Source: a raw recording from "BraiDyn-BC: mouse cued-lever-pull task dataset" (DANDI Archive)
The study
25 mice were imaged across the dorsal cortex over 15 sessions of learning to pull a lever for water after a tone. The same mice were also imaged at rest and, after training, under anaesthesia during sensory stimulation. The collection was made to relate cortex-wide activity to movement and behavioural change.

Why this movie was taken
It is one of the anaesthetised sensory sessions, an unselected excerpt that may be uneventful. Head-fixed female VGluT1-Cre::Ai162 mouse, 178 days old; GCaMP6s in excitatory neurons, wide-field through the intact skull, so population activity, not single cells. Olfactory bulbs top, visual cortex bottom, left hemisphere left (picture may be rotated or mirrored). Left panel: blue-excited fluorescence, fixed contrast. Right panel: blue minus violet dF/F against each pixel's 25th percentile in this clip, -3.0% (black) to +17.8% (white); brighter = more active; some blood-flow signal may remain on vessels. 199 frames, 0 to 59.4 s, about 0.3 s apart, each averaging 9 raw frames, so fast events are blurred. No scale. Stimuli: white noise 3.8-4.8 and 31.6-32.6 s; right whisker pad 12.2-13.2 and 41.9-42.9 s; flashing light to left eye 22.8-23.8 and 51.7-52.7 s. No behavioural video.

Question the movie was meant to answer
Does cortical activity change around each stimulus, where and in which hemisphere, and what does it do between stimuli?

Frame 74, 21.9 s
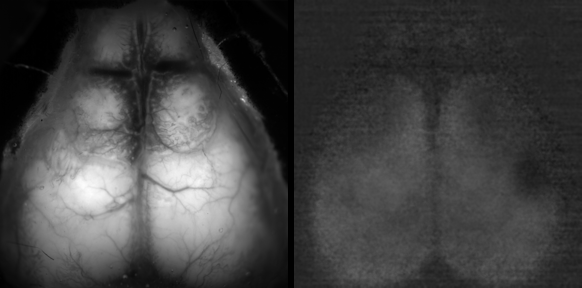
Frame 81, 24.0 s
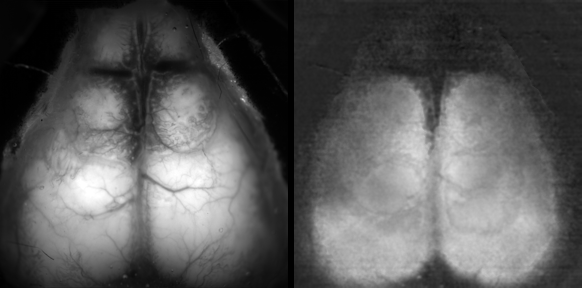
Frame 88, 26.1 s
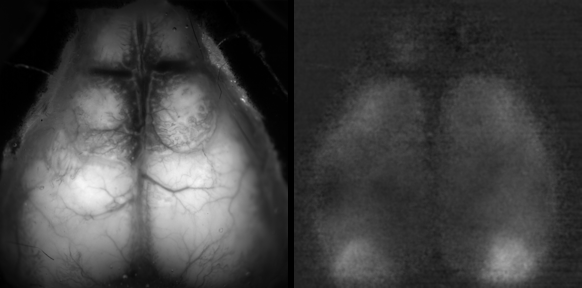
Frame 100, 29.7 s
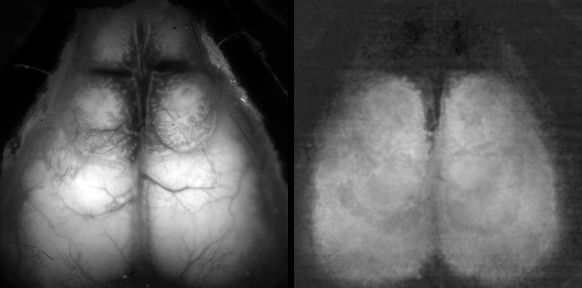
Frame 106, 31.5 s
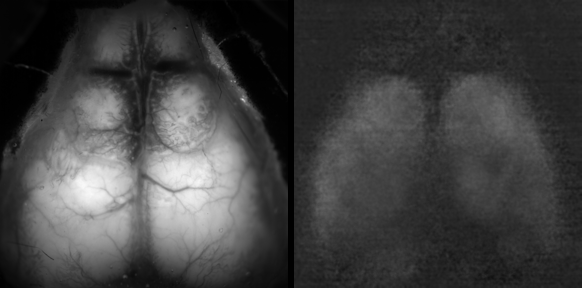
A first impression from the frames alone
Visual cortex fires a second, confined burst 1.4 to 2 s after each flash ends. Seen: after both left-eye flashes, compact visual patches brighten again while the first wave fades elsewhere. The right peaks near 14% at 25.2 s; the right reaches 12% at 54.3 s and the left 11% at 54.6 s. The pair appears after both flashes and after no unprompted posterior wave of similar size; the nearest mimic is a weak left-only refiring at 30.6 s. Known: slow late V1 depolarisation after flashes is reported in awake mice (PMC4537103). Inference: a light-off, thalamic rebound or slow retinal after-response, recruiting the left through callosal links or stray light. A strong bilateral late response under anaesthesia is not predicted by the background.

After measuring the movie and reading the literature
Visual cortex stays driven after flashes end
In two anaesthetised mice, one second of flickering light to the left eye was followed, more than a second after the light stopped, by extra activity in small patches of visual cortex, usually on both sides of the brain, while in some trials the first brain-wide wave faded around them.

Under this anaesthesia the cortex cycles through broad waves every few seconds. After a one-second red flicker to the left eye, compact patches in lateral visual cortex outlast the first wave, usually on both sides.

What counts against a clean 'second burst' comes first. A patch that re-brightens in absolute terms while its surround does not is seen in 3 of 12 patches (six flashes, two sides), all in the main movie. In the same mouse's first flash next day nothing re-rises, and in six patches the surround rises too. Mouse #63, with one flash, shows similar patches after noise and in spontaneous waves. The tests that would fix the cause, namely flash length, shielding the right eye, thalamic recording and full-session averages, cannot be run on these clips.

What holds is this. With patch positions from the other flash, late patch-minus-surround excess is above every non-flash window in 11 of 12 patches. Corrected for indicator decay, local drive is renewed 1.9-2.5 s after onset in 12 of 12, narrowly in three, and forms a separate second hump beyond any non-flash case in 7 of 12. Eleven noise or whisker events in these movies give nothing similar. The excess peaks 2.2-2.9 s after onset. Blue fluorescence alone shows it, and frame averaging, the fixed baseline and display limits cannot create it. These counts come from two mice.

The cause is inferred. A prompt light-off response is too fast (established knowledge). A delayed reactivation in visual cortex or its thalamic loop fits best, about 55%; a simply prolonged visual response is the main rival, and a second slow wave the next. How the left side is recruited is open: it had not moved two frames after onset in three of six flashes, but had risen in two.

The source paper reports right occipital activity to left-eye light and averages the first 2 s, before the excess peaks. The nearest known result, PMC4537103 (opened in passages), is a late V1 response at 0.4-2 s to brief flashes in awake mice, not evident in LFP for flashes over 200 ms and imaged in one hemisphere. What remains new is the anaesthetised, flicker-driven and often bilateral form, which ten searches did not find. Averaging all flash trials from the 25 mice would show whether it is general.

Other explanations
1) Prolonged visual response: visual cortex stays driven for about 2.5 s while the global wave ends earlier; no separate burst. 28%. For: 5 of 12 patches lack a clear second hump; other6 3.8 s has a plateau or slow fall only. Against: 7 of 12 exceed any non-flash hump.
2) A second slow (Up-state) wave joined most strongly by visual cortex. 12%. For: surround re-rises in 6 of 12. Against: in main the surround does not re-rise (0.0-0.1%).
3) Fast light-off response. 3%. 1.2-1.9 s after offset is too late (established knowledge). A slow retinal after-response is untested and counts as a subcortical variant of the best explanation.
4) Blood flow or subtraction. <2%. Blue alone shows it; implied violet change in cores -1.4 to 0.9%, with core-minus-ring at most 0.9%.
5) LED leak. <1%. Red LED, 536/40 emission filter, signal after light-off.
6) Stray light to the right eye as the source of the left patch: not excluded; 3 of 6 flashes argue against, 2 are compatible.

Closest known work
PMC4537103 (Funayama 2015; opened in passages) is nearest. Same: flash gives early then late V1 activation (0.4-2 s), also in wide VSD imaging, with subcortical or recurrent origin proposed. Differs: awake mice, 17-50 ms grating flash, right hemisphere imaged only, mainly subthreshold; late LFP not evident for flashes >200 ms. Left as new: anaesthesia, 1 s 10 Hz train, both hemispheres, population calcium.
PMC5429040 (opened in passages): same late V1 response used to induce plasticity; all recordings awake.
PMC3504086 (opened in passages): 1 s full-field flashes evoke V1 bursts under isoflurane in mice; no late bilateral patch in passages read.
PMC9722264 (opened in passages): wide-field calcium under isoflurane or medetomidine; evoked waves depend on time since the last spontaneous wave; one hemisphere. Late visual component not found in passages read.
PMC12369306 (abstract only): rebound spiking in anaesthetised mouse V1 after optogenetic inhibition; not light-evoked.

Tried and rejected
Saturation (none in patches); subtraction artefact; ROI circularity (leave-one-flash-out; #63 has one flash, so its ROI is not independent); spontaneous waves; general late response to any stimulus (absent in three clean movies, present after noise in #63). The patch-versus-ring hump test weakened 'second burst' to 7 of 12. Core-only two-hump curves look more convincing but partly carry the surround's waves and lack a clear second hump in L at 22.8 s; #73's second flash shows mainly one late wave. A check, using main's ROIs on other6, missed its patch at 3.8 s on the right. A location script crashed at #63. Lateral displacement of late against early patches was not claimed because early maps mix with ongoing waves.
Processing: motion was corrected only by the authors. Averaging 9 raw frames (0.3 s) cannot create a feature lasting over 1 s, but blurs a short gap between humps. A fixed per-pixel 25th-percentile baseline rescales and offsets each pixel for the whole clip and cannot create a flash-timed rise. The excerpt (2 flashes of a session per movie) limits counts and could be unrepresentative.

